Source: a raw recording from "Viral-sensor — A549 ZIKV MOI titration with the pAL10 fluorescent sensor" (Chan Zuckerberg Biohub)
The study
Live A549 human lung adenocarcinoma cells carrying the pAL10 fluorescent Zika-virus sensor were imaged over time on a Dragonfly confocal, in one uninfected control well and three wells given Zika virus at MOI 5, 1 or 0.2 (16 fields per well).

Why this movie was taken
It is one field of well 06, MOI 0.2, the lowest dose of the titration, in a viral-sensor timelapse collection. Left panel: sensor fluorescence (white). Right panel: label-free phase of the same field, one plane. From general knowledge, not the record, such sensors are anchored in the endoplasmic reticulum and move into the nucleus once the viral protease cuts them. There are 100 frames, 30 min apart, from 0 to 49.5 h after the first frame; time since infection is not recorded. Scale is 0.412 µm per pixel. Fluorescence is a projection that may not span the whole cell depth, reduced in size, with gamma 0.7 and fixed contrast; the brightest parts can saturate. Bleaching, drift and focus are uncorrected. Fields of one well may overlap, so they are not independent replicates. The field was not chosen for what it shows.

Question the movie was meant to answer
At this low virus dose, does the sensor's location or brightness change in individual cells, and if so when and in how many, and does cell appearance in phase change?

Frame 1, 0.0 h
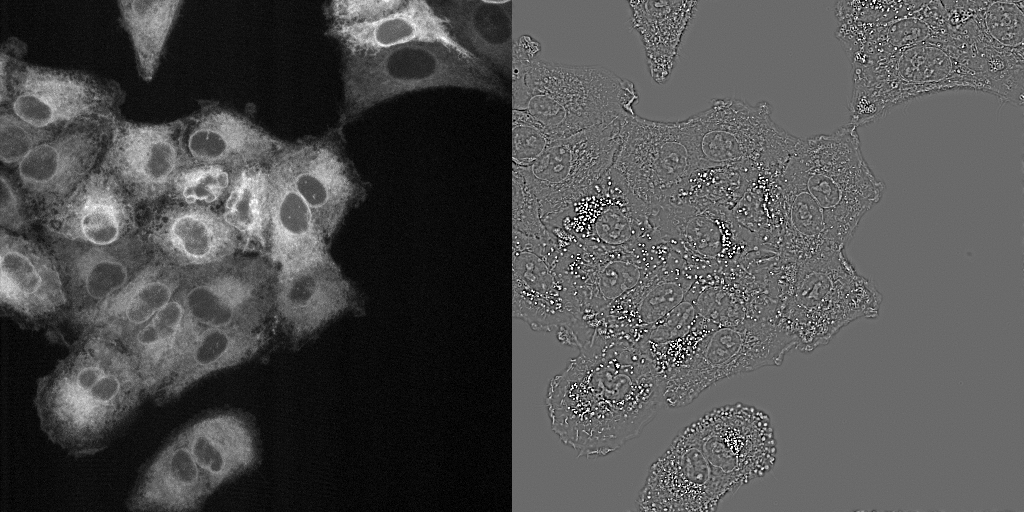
These A549 lung epithelial cells carry a reporter for Zika's protease. The virus translates its genome at the endoplasmic reticulum as one polyprotein, which the viral protease NS2B-NS3 helps cut at the ER membrane. In sensors of this type, the same protease should also cut the reporter from its ER anchor and free it to enter the nucleus. The movie therefore asks which cells build up active protease at low dose, when, and whether they then sicken.

For now the sensor is mostly where an uncut one should be: it fills a reticular cytoplasm and outlines the nuclear envelope, which is continuous with the ER, leaving most nuclei dark. Fine bright dots and a short line inside some nuclei are probably envelope infoldings. Expression differs between neighbours, so each cell needs its own baseline. A few nuclei look greyer, including one speckled nucleus mid-island; ER above or below them in the projection could explain this as well as early cleavage.

The cells are spread and attached, and several appear to hold two nuclei. Two central cells already have crumpled, lobed nuclei wrapped in bright sensor, and refractile granules, perhaps lipid droplets or lysosomes, crowd several others. With infection time unknown, neither feature can yet be blamed on virus.

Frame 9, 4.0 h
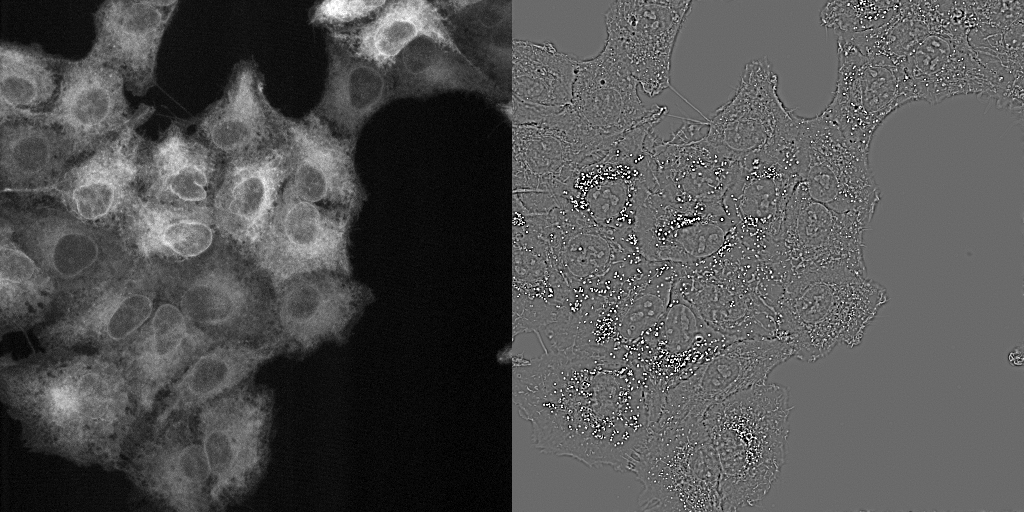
The island is spreading and rearranging, with no clear sign yet of protease activity. Cells extend ruffling lamellae and close most of the space to the upper neighbours, leaving thin strands where contacts pull apart. At the upper right, a dim cell rounds up by 1.5 h with fine retraction fibres, and two dim, flattening cells occupy its place by 2.0 h, so it probably divided.

Many nuclei turn greyer together within the first half hour, then stay no brighter than their cytoplasm and keep their envelope rims. Low-dose infection should convert cells at different times, so a shift in focal depth or cells flattening is likelier than cleavage.

The two crumpled nuclei largely unfold into notched or oval shapes in cells that stay attached, which argues against dying, condensed nuclei; changing cytoskeletal tension or crowding may explain them. The earlier binucleate reading needs correcting: at least the lower pair and the right-edge pair now look like separate adjoining cells. Granules move with their cells without clear build-up.

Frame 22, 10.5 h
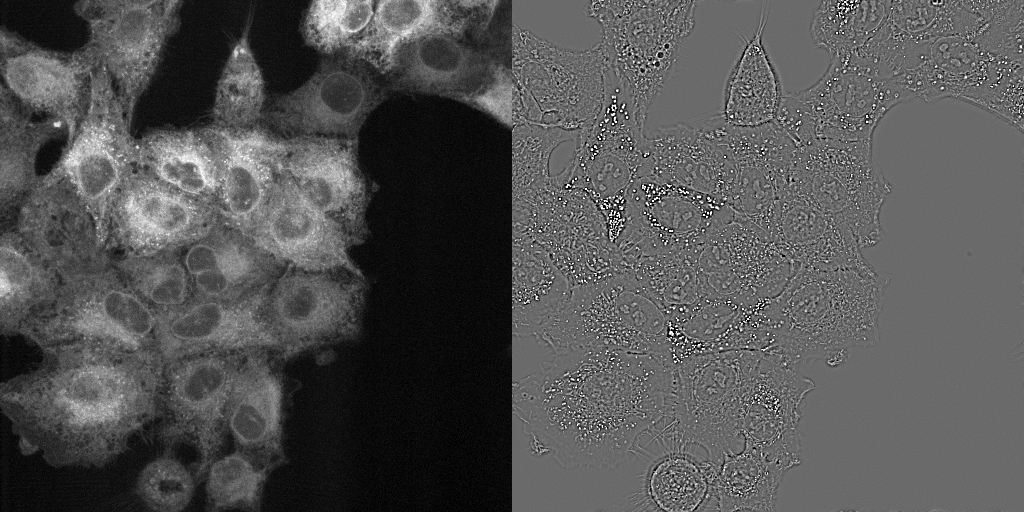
The population is cycling, with still no convincing protease signal. In the middle of the island a dim, spread cell rounds up at 5.5 h on retraction fibres, its sensor wrapped around an irregular dark gap, as expected when condensed chromosomes exclude ER during mitosis. By 6.5 h two rimmed nuclei replace it, one small and one lobed; by about 8.5 h the lobed nucleus looks like two touching spheres beside a shared sensor patch, so this daughter probably rebuilt its envelope unevenly.

Near the lower edge, a cell rounds up at 8.5 h and smaller cells spread there afterwards, and at 10.5 h another is spherical around a dark central zone. The tapering upper cell also rounds up and loses a clear nucleus, and a large dark nucleus at the left of the island becomes a patchy shadow without its rim. Both are probably entering mitosis, when the envelope merges into the ER.

From about 7 h, bright sensor dots accumulate in the cytoplasm of the brightest cells. Sensor aggregation, ER turnover in lysosomes or early viral ER remodelling could each explain them.

Several nuclei darken again inside crisp rims, supporting a focal cause for the earlier greying. The upper crumpled nucleus becomes lobed again, so its unfolding did not last.

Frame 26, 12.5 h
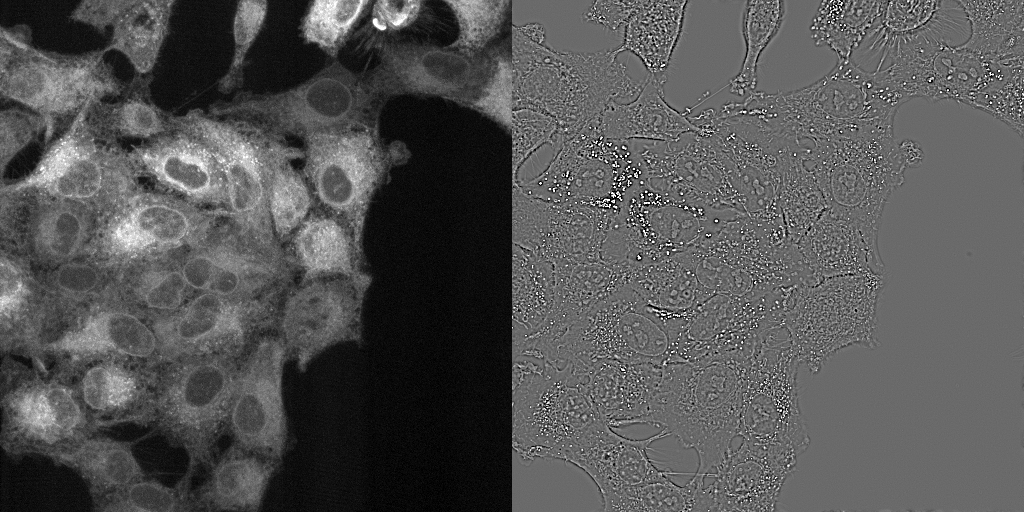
A burst of cell division dominates this interval, and it shows that the sensor behaves as an ER protein through mitosis. The two suspected mitoses are confirmed: the tapering upper cell is two round daughters by 11.0 h, and the left-hand cell rounds up at 11.0 h, then gives two cells with dark, rimmed nuclei. The spherical lower-edge cell also divides.

In a bright right-hand cell, the nuclear envelope is intact at 11.0 h and gone at 11.5 h, leaving sensor-free gaps where condensed chromosomes probably sit; two daughters are present by 12.0 h. The large lower-left cell divides on the same schedule. A bright upper-right cell is now rounded on retraction fibres, probably the next to divide.

New daughters look bright and filled because they are compact and thick, so this is not evidence of cleavage. Most interphase nuclei stay darker than their cytoplasm, including the upper lobed one, now smoother again. Sensor dots persist. Any infection here has not visibly stopped the population from cycling.

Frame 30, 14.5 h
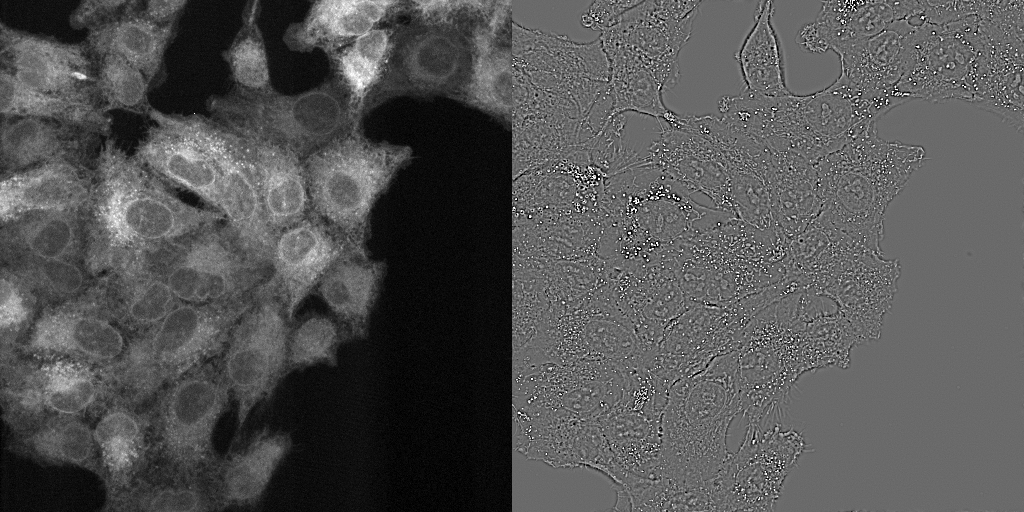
Cells are still dividing, and the newest daughters show that the sensor returns to its uncut, ER-like pattern. The rimless, patchy nucleus at the island's free edge was a cell entering mitosis: by 13.0 h the cell is round with a sensor-free centre, and by 13.5 h two daughters are settling. The rounded upper-right cell gives two bright daughters, and an upper-left cell also divides by 13.0 h. A left-edge cell draws in and brightens, but it still holds a dark, rimmed nucleus at 14.0 h, so this is contraction rather than mitosis.

The bright right-hand daughters from 12.0 h have respread, and sharp envelope rims now surround nuclei dimmer than the nearby cytoplasm. This supports compactness, not cleavage, as the reason they looked filled.

The central pair of touching nuclear spheres now shares one lobed outline beside a common sensor patch, within one cell. The upper nucleus is notched again, with sensor in the notch. Dots persist, but no interphase nucleus convincingly exceeds its cytoplasm.

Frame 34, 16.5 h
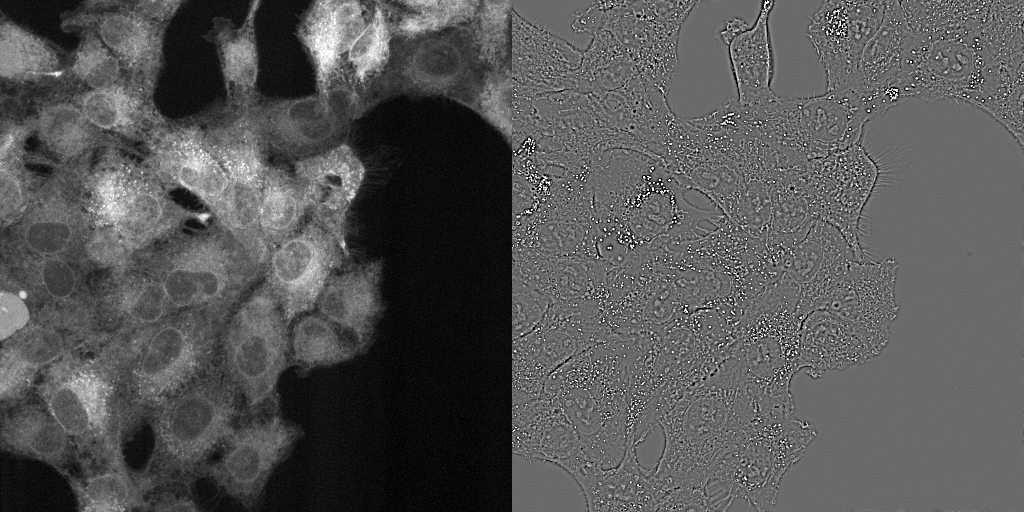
Two cells at the left border give the first signs of Zika protease activity. In the upper-left cell the nucleus, still dimmer than its cytoplasm at 14.5 h, matches it by 15.0-16.0 h with its rim lost, and outshines it by 16.5 h while the cell stays spread. In the left-edge cell a smooth disc appears at 15.0 h and becomes a bright, sharply bounded, nucleus-sized body with the dimmer cell outline still visible around it at 15.5 h; by 16.5 h it is among the brightest objects in the field and carries a small bud. Sensor cut from the ER and imported into an intact nucleus would produce both patterns. Adjacent nuclei keep dark interiors and rims, which argues against a focal shift. Both cells are partly cut off by the border, so cytoplasmic depletion cannot yet be judged.

At the free edge, a spread cell with a dark nucleus at 16.0 h contracts onto retraction fibres by 16.5 h, its sensor surrounding small dark gaps. It is probably entering mitosis, though injury could look similar.

The central lobed nucleus now has one continuous outline, so a single bilobed nucleus is likely. Dots remain clustered in the bright cells.

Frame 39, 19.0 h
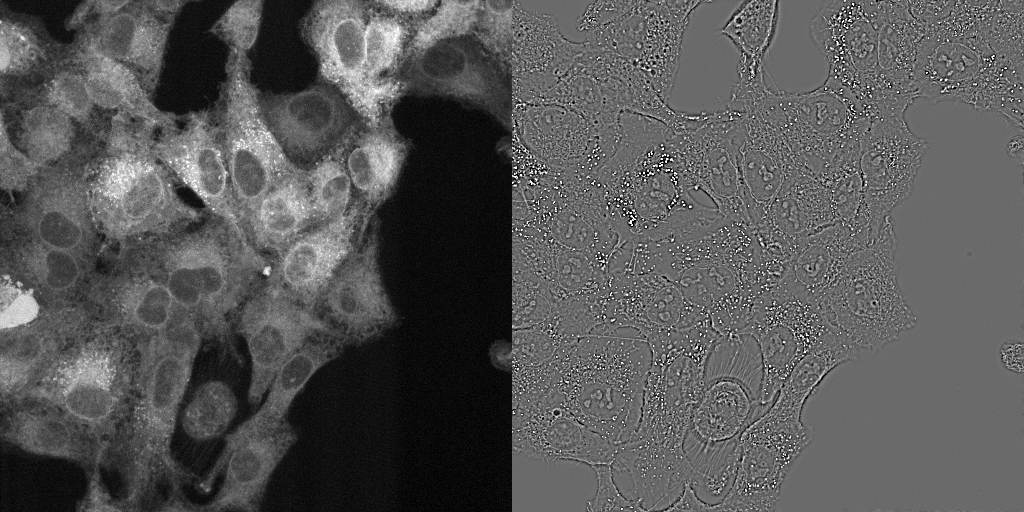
Protease activity strengthens in both left-border cells while the rest of the island stays uncut and keeps dividing. In the upper-left cell the nucleus keeps brightening as its cytoplasm thins to dim granular sensor, and by 19.0 h it is about twice as bright as the cytoplasm. This reciprocal shift is what continuing cleavage and nuclear import should give. The left-edge nucleus also brightens steadily without reaching the display limit, so the gain is real, while the sensor around it breaks into bright beads and by 17.5 h a cluster of bright blebs surrounds it. Such blebbing suggests a converted cell beginning to die.

The contracted free-edge cell was in mitosis: two rounded daughters are present by 17.0 h, and by 18.0 h they have respread with dark, rimmed nuclei, which rules out injury. Between 18.5 and 19.0 h a large lower cell rounds up on long retraction fibres and loses its clear dark nucleus, so it is probably entering mitosis too.

Elsewhere nuclei stay darker than their cytoplasm, and dots remain perinuclear. The bilobed nucleus persists. A tapering upper cell breaks contact at 17.0 h, then reaches back to the island.

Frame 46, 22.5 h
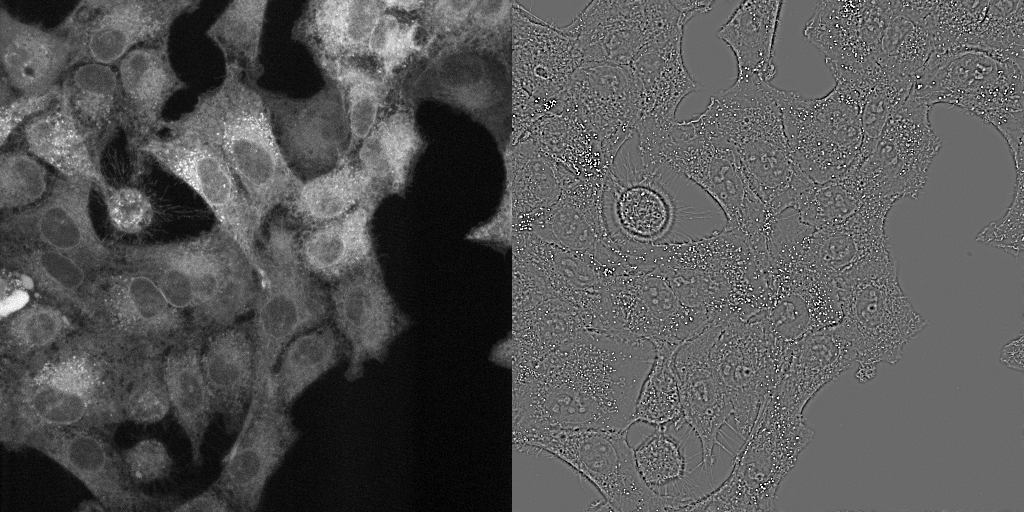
The upper-left cell shows clear protease conversion, then suddenly loses the nuclear compartment that held its sensor. Its nucleus is about three times brighter than the surrounding cytoplasm at 20.0-20.5 h. From 20.0 h a sensor-free body with a sharp phase rim, probably a vacuole, lies against it, and by 21.0-22.0 h the nucleus is notched to a crescent around such bodies. Zika is known to cause cytoplasmic vacuoles and paraptosis-like death in other cells (PMC7508361). At 22.5 h, within one 30 min step, the sensor spreads evenly through the cell, with little change in the total signal there. The envelope has therefore probably ruptured, although breakdown at mitotic entry could look the same. The left-edge nucleus shrinks and brightens, with bright beads around it, as in a dying, condensing cell.

Unconverted cells keep cycling. The large lower cell has two compact daughters by 19.5 h, which respread. A lower-edge cell contracts around a sensor-free gap at 22.0 h, and two compact, adjoining cells replace it by 22.5 h. The bright, granule-rich central cell is still spread at 22.0 h but spherical on retraction fibres by 22.5 h, its dots packed within; it has probably entered mitosis, but only daughters would exclude injury.

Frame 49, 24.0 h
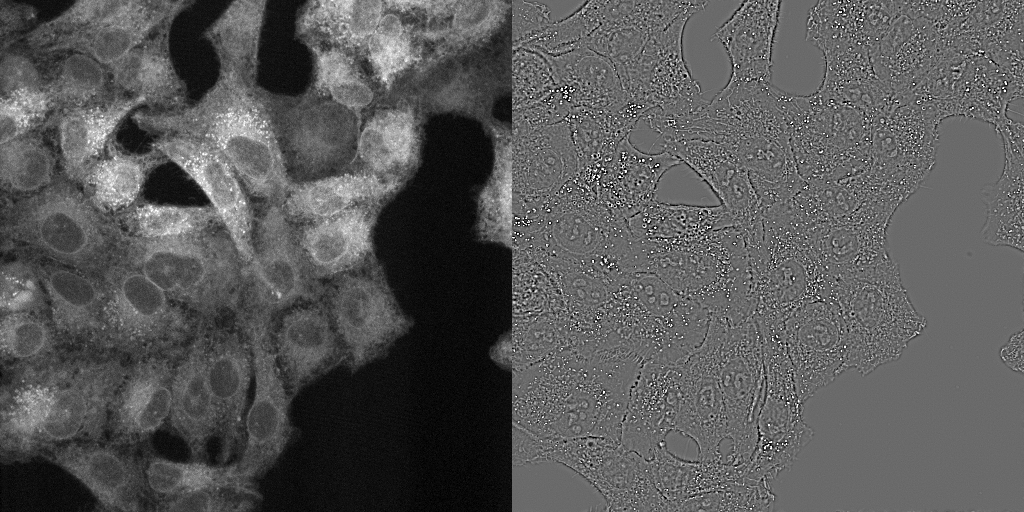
Both converted left-border cells now fail, while unconverted cells divide normally. In the upper-left cell the released sensor fills the whole cell evenly, with a few bright specks, as the cell rounds and turns coarsely granular in phase at 23.0-24.0 h. No daughters are seen before it moves out at the border, so injury is likelier than mitosis. The left-edge nucleus reaches its brightest at 23.0-23.5 h, then at 24.0 h its intense signal is lost in a single step. A coarsely granular body remains in phase at the same place, so the cell probably lost its membrane integrity and leaked sensor, rather than being swept away. These losses come roughly eight to nine hours after the nuclei began to fill.

Division of the bright, granule-rich central cell rules out injury as the reason it rounded up: it has split into two compact daughters by 23.0 h, and these spread along the gap by 24.0 h. Both inherit sensor dots and phase granules, so whatever makes the dots did not stop this cell from dividing. Their nuclei are only beginning to emerge from thick, bright cytoplasm, so their fill is not evidence of cleavage. The compact lower-edge pair also respreads and regains visible nuclei. Other interphase nuclei, including the bilobed one, keep rims and stay no brighter than their cytoplasm.

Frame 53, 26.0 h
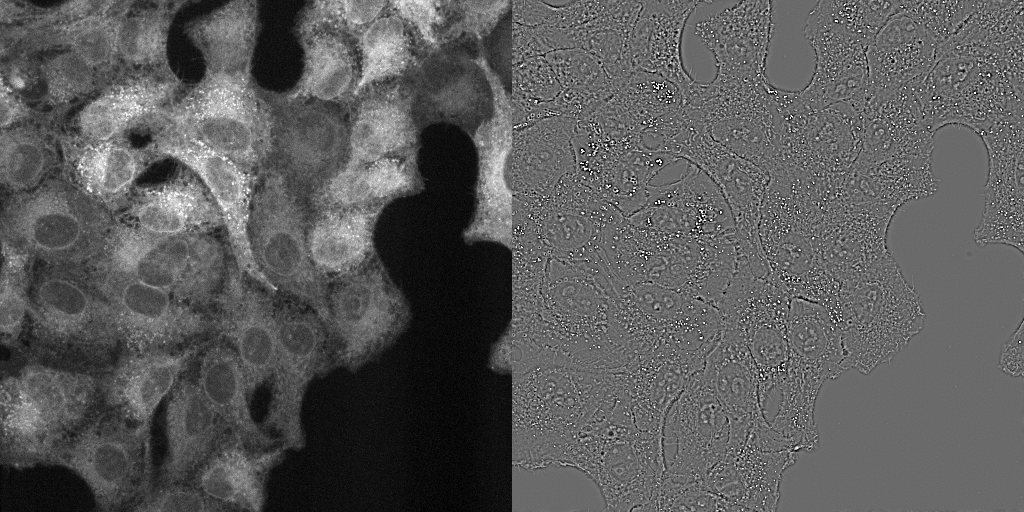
The divided central cell's daughters are now rebuilding interphase structure, and their sensor resolves into an uncut, ER-like pattern. At 24.0 h thick, bright cytoplasm partly veiled their nuclei, but by 25.5 h both show rims around nuclei dimmer than the adjacent cytoplasm. This confirms that compactness caused their earlier fill. Their sensor dots and granules gather beside the nuclei, where a recovering secretory and lysosomal system would probably concentrate them, although the dots' identity remains unknown.

These daughters and their neighbours extend thin lamellae carrying a fine sensor network and steadily shrink the central gap. Cells also slide past each other at the lower free edge, opening narrow slits. No new, clearly rounded mitosis appears, so the division burst has paused in this field.

The bilobed nucleus becomes more notched, then smoother and elongated by 26.0 h, while its neighbour stays oval; this reversibility favours mechanical deformation over nuclear breakdown. At the upper-left border a granular, well-outlined cell comes into view, and at 26.0 h a small bright body appears beside a sensor-poor rounded area within it. Bright body and emptied cytoplasm together resemble a converted cell, either a new one or what remains of the earlier one. Elsewhere no nucleus shows sensor accumulation.

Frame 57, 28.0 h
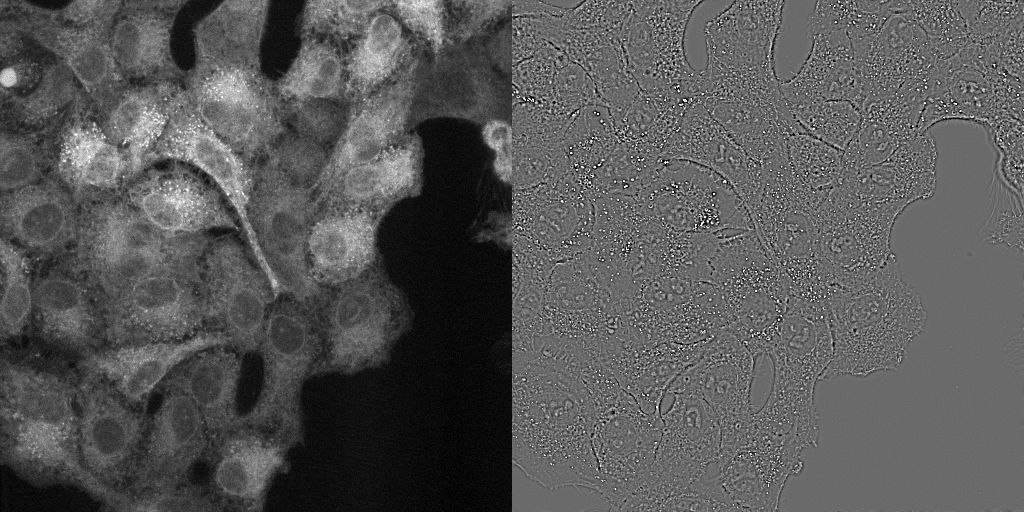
Division has resumed among the uncut cells. A dim cell inside the sheet has a dark interphase-like nucleus at 27.0 h. By 27.5 h it is compact, and its sensor surrounds a sharp, lens-shaped gap, probably the chromosomes aligned in metaphase and excluding ER. By 28.0 h two small, dim cells occupy its place, consistent with daughters. At the right edge, a bright cell still spread around a dark nucleus at 27.5 h retracts to a compact body by 28.0 h, leaving long retraction fibres. It is probably entering mitosis, but injury remains possible.

The bright body near the upper-left border now sits clearly inside a cell whose cytoplasm is almost empty of sensor apart from scattered dots. It is about 8 µm across, smaller than neighbouring nuclei, and below the display limit. It is probably a condensed or lobed nucleus holding cleaved sensor, so this cell counts as a likely conversion, though its nuclear identity rests on shape and position alone.

Migrating cells have nearly closed the central gap, and one trails a thin process. Many nuclei darken and grey together between time points, favouring focus over cleavage there.

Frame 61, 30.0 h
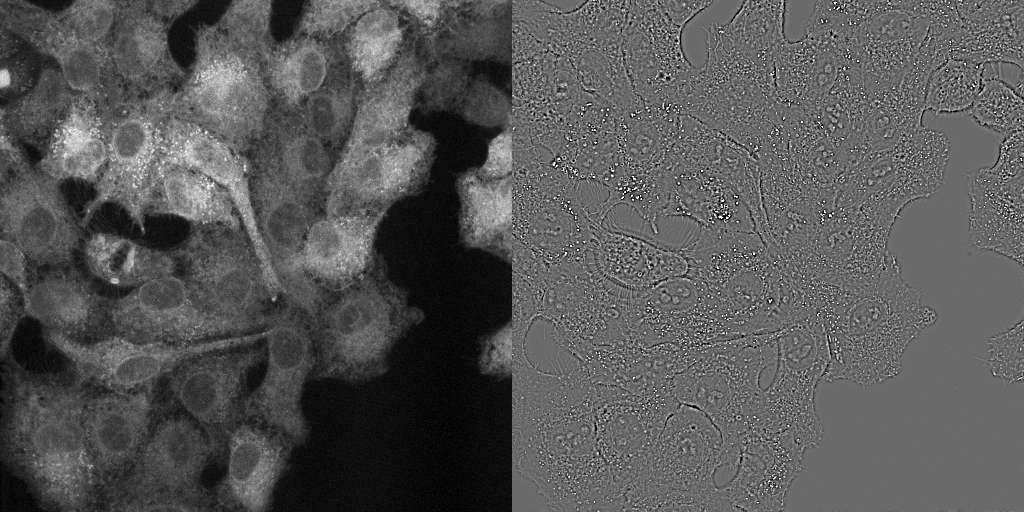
Cell division continues, and daughters still return the sensor to an uncut, ER-like pattern. The contracted right-edge cell was in mitosis, not injured: two bright cells occupy its place by 28.5 h and spread by 30.0 h. Their nuclei are still hidden by bright, probably thick cytoplasm, so their fill says nothing about cleavage. The two dim daughters inside the sheet regain dark, rimmed nuclei from 29.0 h.

A dim upper-right cell goes from a clear interphase nucleus at 29.0 h, to a contracted body with an irregular sensor-free gap at 29.5 h, to two compact cells at 30.0 h. In the centre, a spread cell retracts onto fibres by 30.0 h, its sensor surrounding dark gaps crossed by a bright streak. It is probably in mitosis, and its retraction helps reopen the central gap, so that closure was temporary.

The upper-left cell keeps its bright compact body and emptied, dotted cytoplasm, as a converted cell should. A cell at the left of the island has lost the crisp rim and dark interior its nucleus showed at 27.5 h, but the nucleus is still no brighter than the adjacent sensor patch; focus or early cleavage could explain this.

